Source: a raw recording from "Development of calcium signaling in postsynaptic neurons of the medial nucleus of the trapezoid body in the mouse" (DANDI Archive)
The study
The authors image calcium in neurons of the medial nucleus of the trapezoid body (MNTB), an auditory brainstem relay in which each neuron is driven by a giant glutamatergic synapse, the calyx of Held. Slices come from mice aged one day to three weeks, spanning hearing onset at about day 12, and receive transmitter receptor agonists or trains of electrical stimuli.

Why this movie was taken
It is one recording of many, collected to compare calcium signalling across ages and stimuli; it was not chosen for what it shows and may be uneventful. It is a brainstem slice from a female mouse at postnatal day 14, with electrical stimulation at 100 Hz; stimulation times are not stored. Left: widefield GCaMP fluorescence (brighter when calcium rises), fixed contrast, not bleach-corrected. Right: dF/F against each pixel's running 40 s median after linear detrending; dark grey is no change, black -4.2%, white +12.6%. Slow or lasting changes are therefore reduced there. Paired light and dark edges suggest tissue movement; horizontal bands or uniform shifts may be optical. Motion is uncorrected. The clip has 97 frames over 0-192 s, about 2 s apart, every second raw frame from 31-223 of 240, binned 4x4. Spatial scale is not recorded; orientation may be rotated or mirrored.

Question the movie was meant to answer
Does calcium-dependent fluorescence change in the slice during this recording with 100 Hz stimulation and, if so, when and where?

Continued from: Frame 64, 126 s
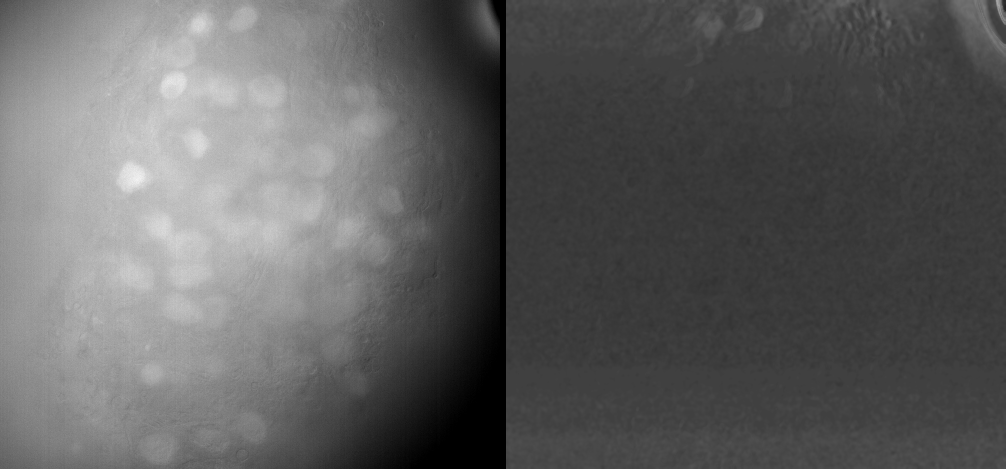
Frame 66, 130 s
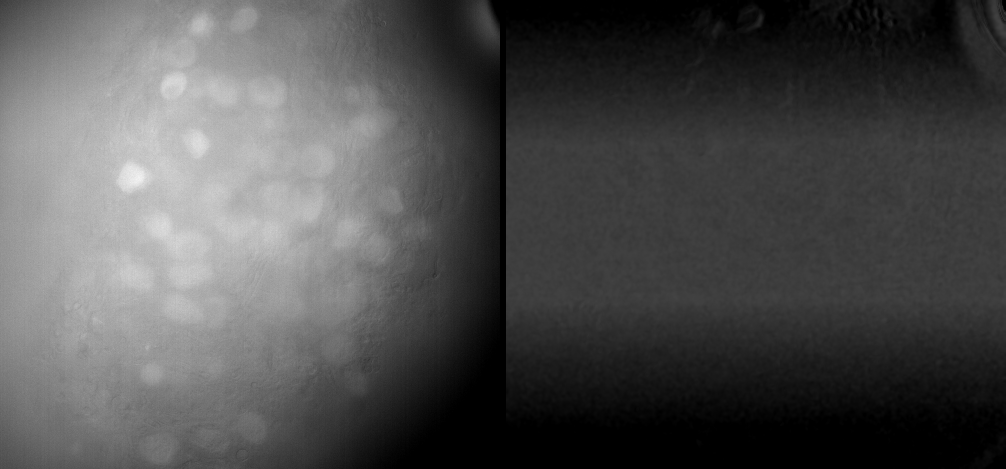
The MNTB neurons show no calcium response to a train between 126 and 130 s. The central somata stay flat while dF/F falls along two opposite edges by 128 s, then deepens and spreads inward by 130 s. Somata, fibres and cell-poor margin darken together along straight fronts, so this is again most likely optical. Parts of both edges now reach the display's lower limit, so a modest calcium rise in neurons there could be hidden; the raw somata give no sign of one.

Of the lighter pair on the object's edge, one soma is now mainly an outline and the other is barely distinct from its surroundings. Their loss of filled contrast could be a small calcium rise fading, but it coincides with the darkening and leaves rims, so it is not clear evidence of clearance. With nearby fibres still rippled, displacement or refocusing remains the better guess. The rest of the nucleus hardly moves, so the imposed strain appears to be holding.

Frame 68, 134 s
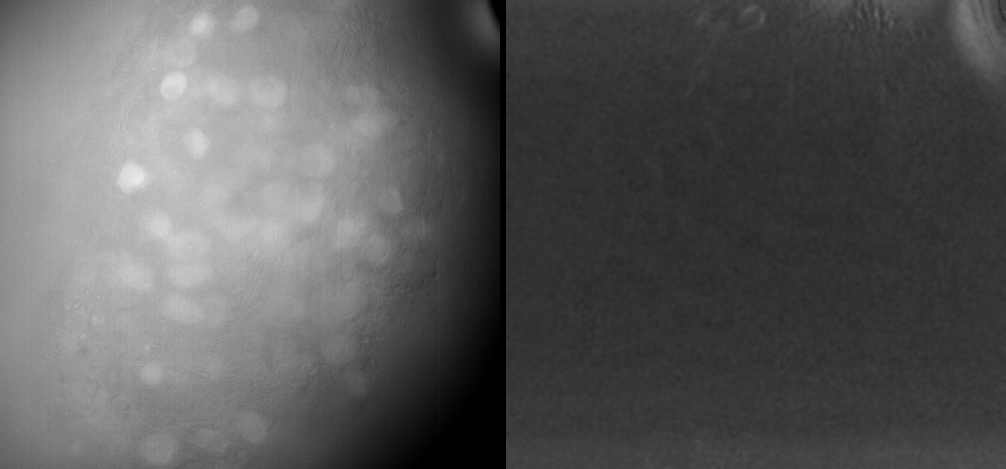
The MNTB neurons show no calcium response to a train between 130 and 134 s. The edge darkening recedes slightly by 132 s and is gone by 134 s, uncovering somata far from the object that are as flat as the tissue around them. The central nucleus dims very slightly at the same time, in cells and neuropil alike, so this is still best explained optically. A large load lasting through the dark period is unlikely in the uncovered cells, though a brief one could be missed.

Of the pair at the object's edge, one soma remains mainly a light outline and the other only faint fragments, even with the band lifted. Their filled contrast has therefore gone, but the remaining rim and the rippled fibres favour displacement, or the running median catching up, over calcium clearance.

The object's border becomes lighter in dF/F, beyond the general recovery. It may be shifting slightly, but the somata nearby hardly move, so no new tissue strain is evident.

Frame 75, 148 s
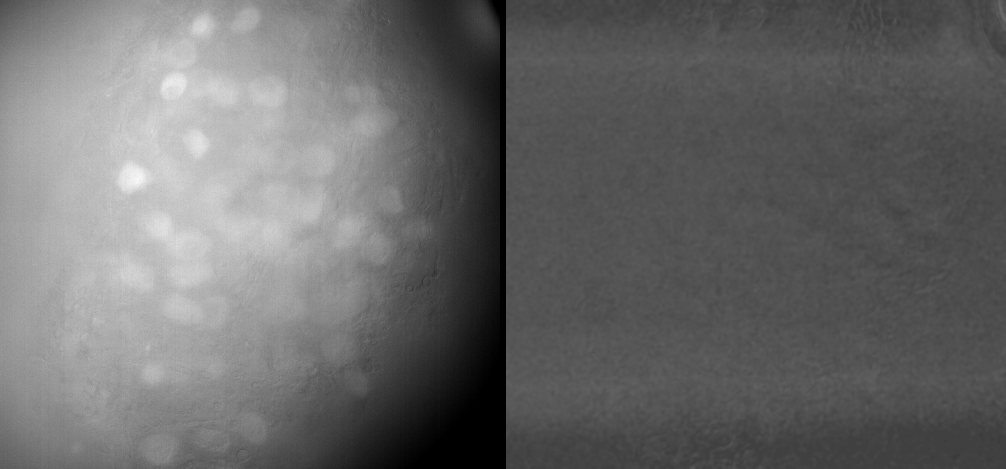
The MNTB neurons show no recognisable calcium response to a train from 134 to 148 s. The central nucleus moves from slightly below to slightly above its running median, but somata, the neuropil between them and the cell-poor margin brighten together, and no cell stands out. Calyx-driven calcium should pick out individual principal neurons, so a shared optical or baseline shift is more likely than activity throughout the nucleus. Deep edge darkening at 138 and 146 s largely lifts within about 2 s each time and uncovers no loaded somata, though brief responses could be hidden.

The pair at the object's edge loses its remaining outlines by 148 s without moving back in raw fluorescence. As with the earlier rims, the running median has probably absorbed their new positions; calcium clearance is not needed to explain it. Faint light and dark texture on the dim side and ripples in fibres near the object suggest slight residual movement, while the imposed displacement holds.

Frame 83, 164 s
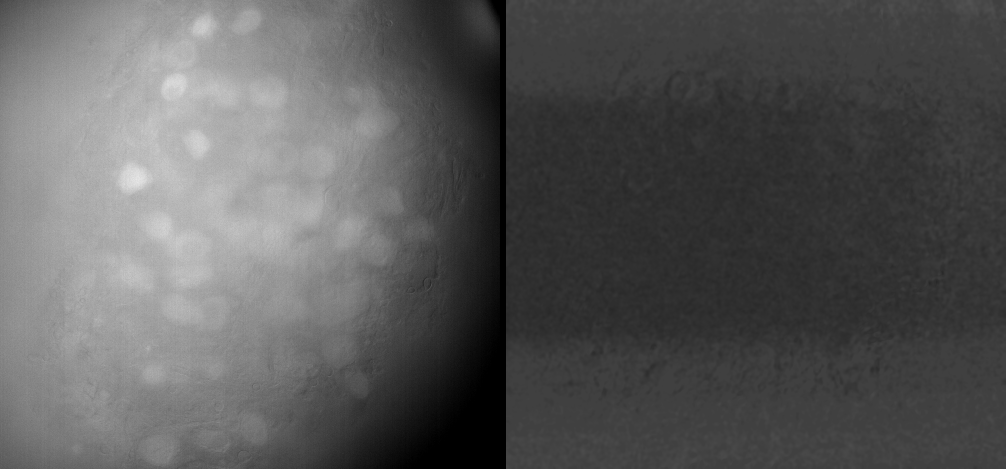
The MNTB neurons show no calcium response to a train between 148 and 164 s. The dimming now falls on the centre of the nucleus: by 164 s the central somata drop below their running median together with the neuropil and the cell-poor margin, while cells at both edges stay near zero. Because the darkening is not tied to one region of tissue and still ends in straight fronts, an optical cause is more likely than cells losing calcium. The featureless centre at 162 s only means those pixels sit at their median, so it is not evidence of quiet neurons, and the dimming could hide a small response.

The brightest soma carries a light sliver beside a darker patch from about 154 to 162 s, which fits slight displacement better than calcium filling the cell. The object's border also changes around 154–156 s, probably a small shift, but nearby somata barely move and the imposed strain largely holds.

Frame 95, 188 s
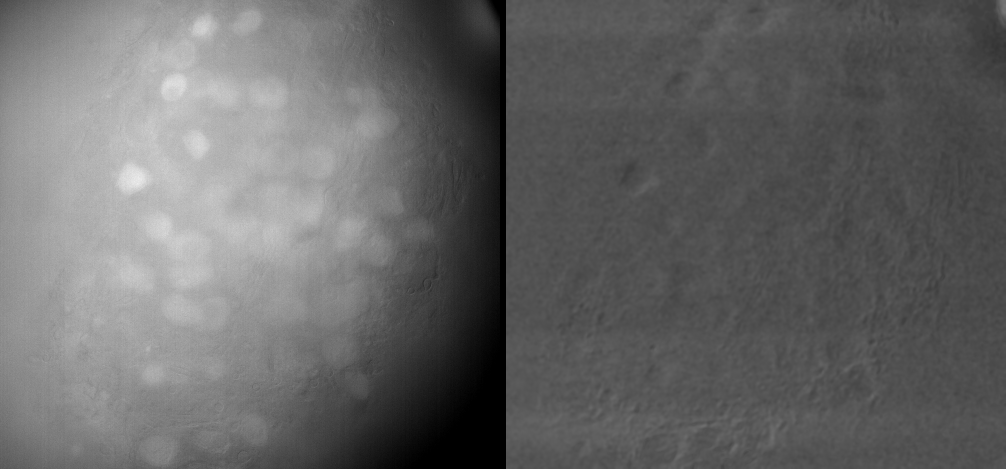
The MNTB neurons show no recognisable calcium response to a train between 164 and 188 s. The dimming spreads from the central nucleus to nearly the whole field by 172 s, then reverses, leaving somata, neuropil and cell-poor margin together slightly above their running median by 184-188 s. A slow rise shared by all tissue fits an optical or baseline shift better than calyces driving every neuron. Several somata near the edge beside the object are even slightly darker than the neuropil around them at 188 s, the wrong sign for calcium entry.

The tissue is also shifting again. By 188 s the brightest soma has a dark rim opposite a light one, fibres along the dim margin and the edge far from the object regain their texture, and the object's border changes. The object may be moving a little and tugging the slice, but somata shift far less than at 92-98 s, so most of the earlier displacement remains.

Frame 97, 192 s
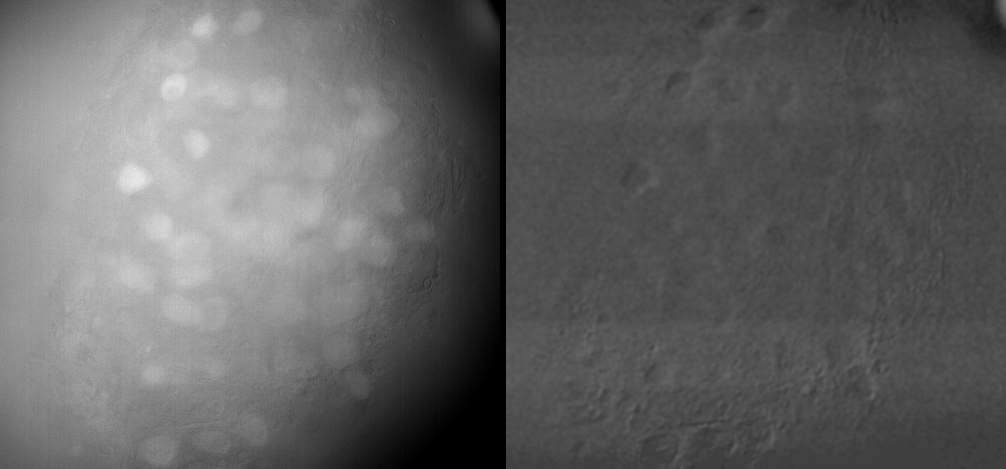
The MNTB neurons end the recording without a recognisable calcium response, while the tissue movement seen at 188 s continues. Several somata near the edge beside the object darken further over 4 s, one across most of its body, and a central soma becomes faintly darker. Falling resting calcium could do this, but the fibre texture sharpens and the dark fringe by the object widens at the same time, so refocusing or slight displacement is the better guess. The raw somata hardly move. Straight bands still cross cells and neuropil alike, most likely optically.

Over the whole clip, then, fluorescence changes mainly through these bands and through the deformation with its diffuse brightening at 94-100 s. The train probably fell at about 92 s, because other recordings cut over the same raw frames brighten then. No soma shows a clear rise and decay of its own. Calyces may not have been recruited, postsynaptic calcium may have been too small or brief for 2 s sampling, or a response may be buried in the diffuse rise, where strain and illumination changes overlap it. These frames cannot separate those possibilities, or show that the synapses failed.

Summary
Each MNTB principal neuron is normally driven by a calyx of Held, whose glutamate opens AMPA and NMDA receptors and triggers spikes. Calcium entering through receptors and voltage-gated channels should brighten GCaMP in individual, recruited somata during a 100 Hz train, then fade as pumps and exchangers clear it. At P14 the synapse is known to be speeding up, so brief loads may be small.

Here the neurons stayed near baseline, with only slight tissue rocking, to about 70 s. A few somata then lightened slowly to 90 s, probably as early displacement. At 92-98 s the tissue near an object at the field's corner was strained, moving most beside it and hardly at all at the far edge. Fluorescence rose diffusely at the same time, by about 1-1.5% in the central nucleus and more beside the object, until 100 s. The tissue partly settled by 104 s, then crept slowly back but stayed mostly displaced to 192 s. Straight bands of dF/F change (for example 84, 104 and 130 s) and field-wide shifts crossed somata, neuropil and cell-poor margin together, so they are most likely optical.

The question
Fluorescence changes, but no soma shows a clear calcium rise and decay attributable to 100 Hz stimulation. The train probably came at about 92 s: in four other recordings cut over the same raw frames, the middle of the field peaks at 94 s, and in two a few somata clearly fill. Here the diffuse rise at 94-100 s is therefore the best candidate for a response. It cannot be assigned to calcium, because no tracked soma gained more than about 1% over its surroundings, the fall at 102 s resembles the field-wide optical shifts, and the extra brightness beside the object remained with the displacement. The other candidates, the group at 70-90 s and the pair at 120-134 s, share their brightest cell; the pair's dF/F contrast faded with little change in the cells' own brightness, so it does not show calcium clearance. The movie shows no large, cell-specific response, but cannot exclude small, brief, diffuse or band-hidden ones, or show that the synapses failed.

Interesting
1. Strain did not produce a visible lasting calcium rise in most neurons, although somata moved by about a cell width. They may tolerate this load, or refocusing may mask a response. Confidence is low; repeat controlled indentation with a calcium-insensitive red marker and fast volumetric imaging.

2. The strain began with the probable stimulus, was uneven, and partly reversed: somata near the object regained roughly a quarter to two fifths of their shift by 192 s. A stimulating electrode that moved as current passed is a guess, and slow viscoelastic recoil is plausible, since mouse brain slices are strongly viscoelastic [PMC6104037]. I am confident of the graded shift and partial return, but not the cause. Log stimulus times, film the electrode, and repeat the train with receptors and spikes blocked: movement should stay while synaptic calcium goes.

3. A few somata stayed much brighter than their neighbours throughout, even after displacement. They could express more GCaMP, lie nearer focus or have higher resting calcium. The brightness difference is clear; its cause is unknown. Compare a co-expressed reference fluorophore, calibrate with ionomycin and zero or high calcium, and patch bright and dim cells to test health and calyx input.

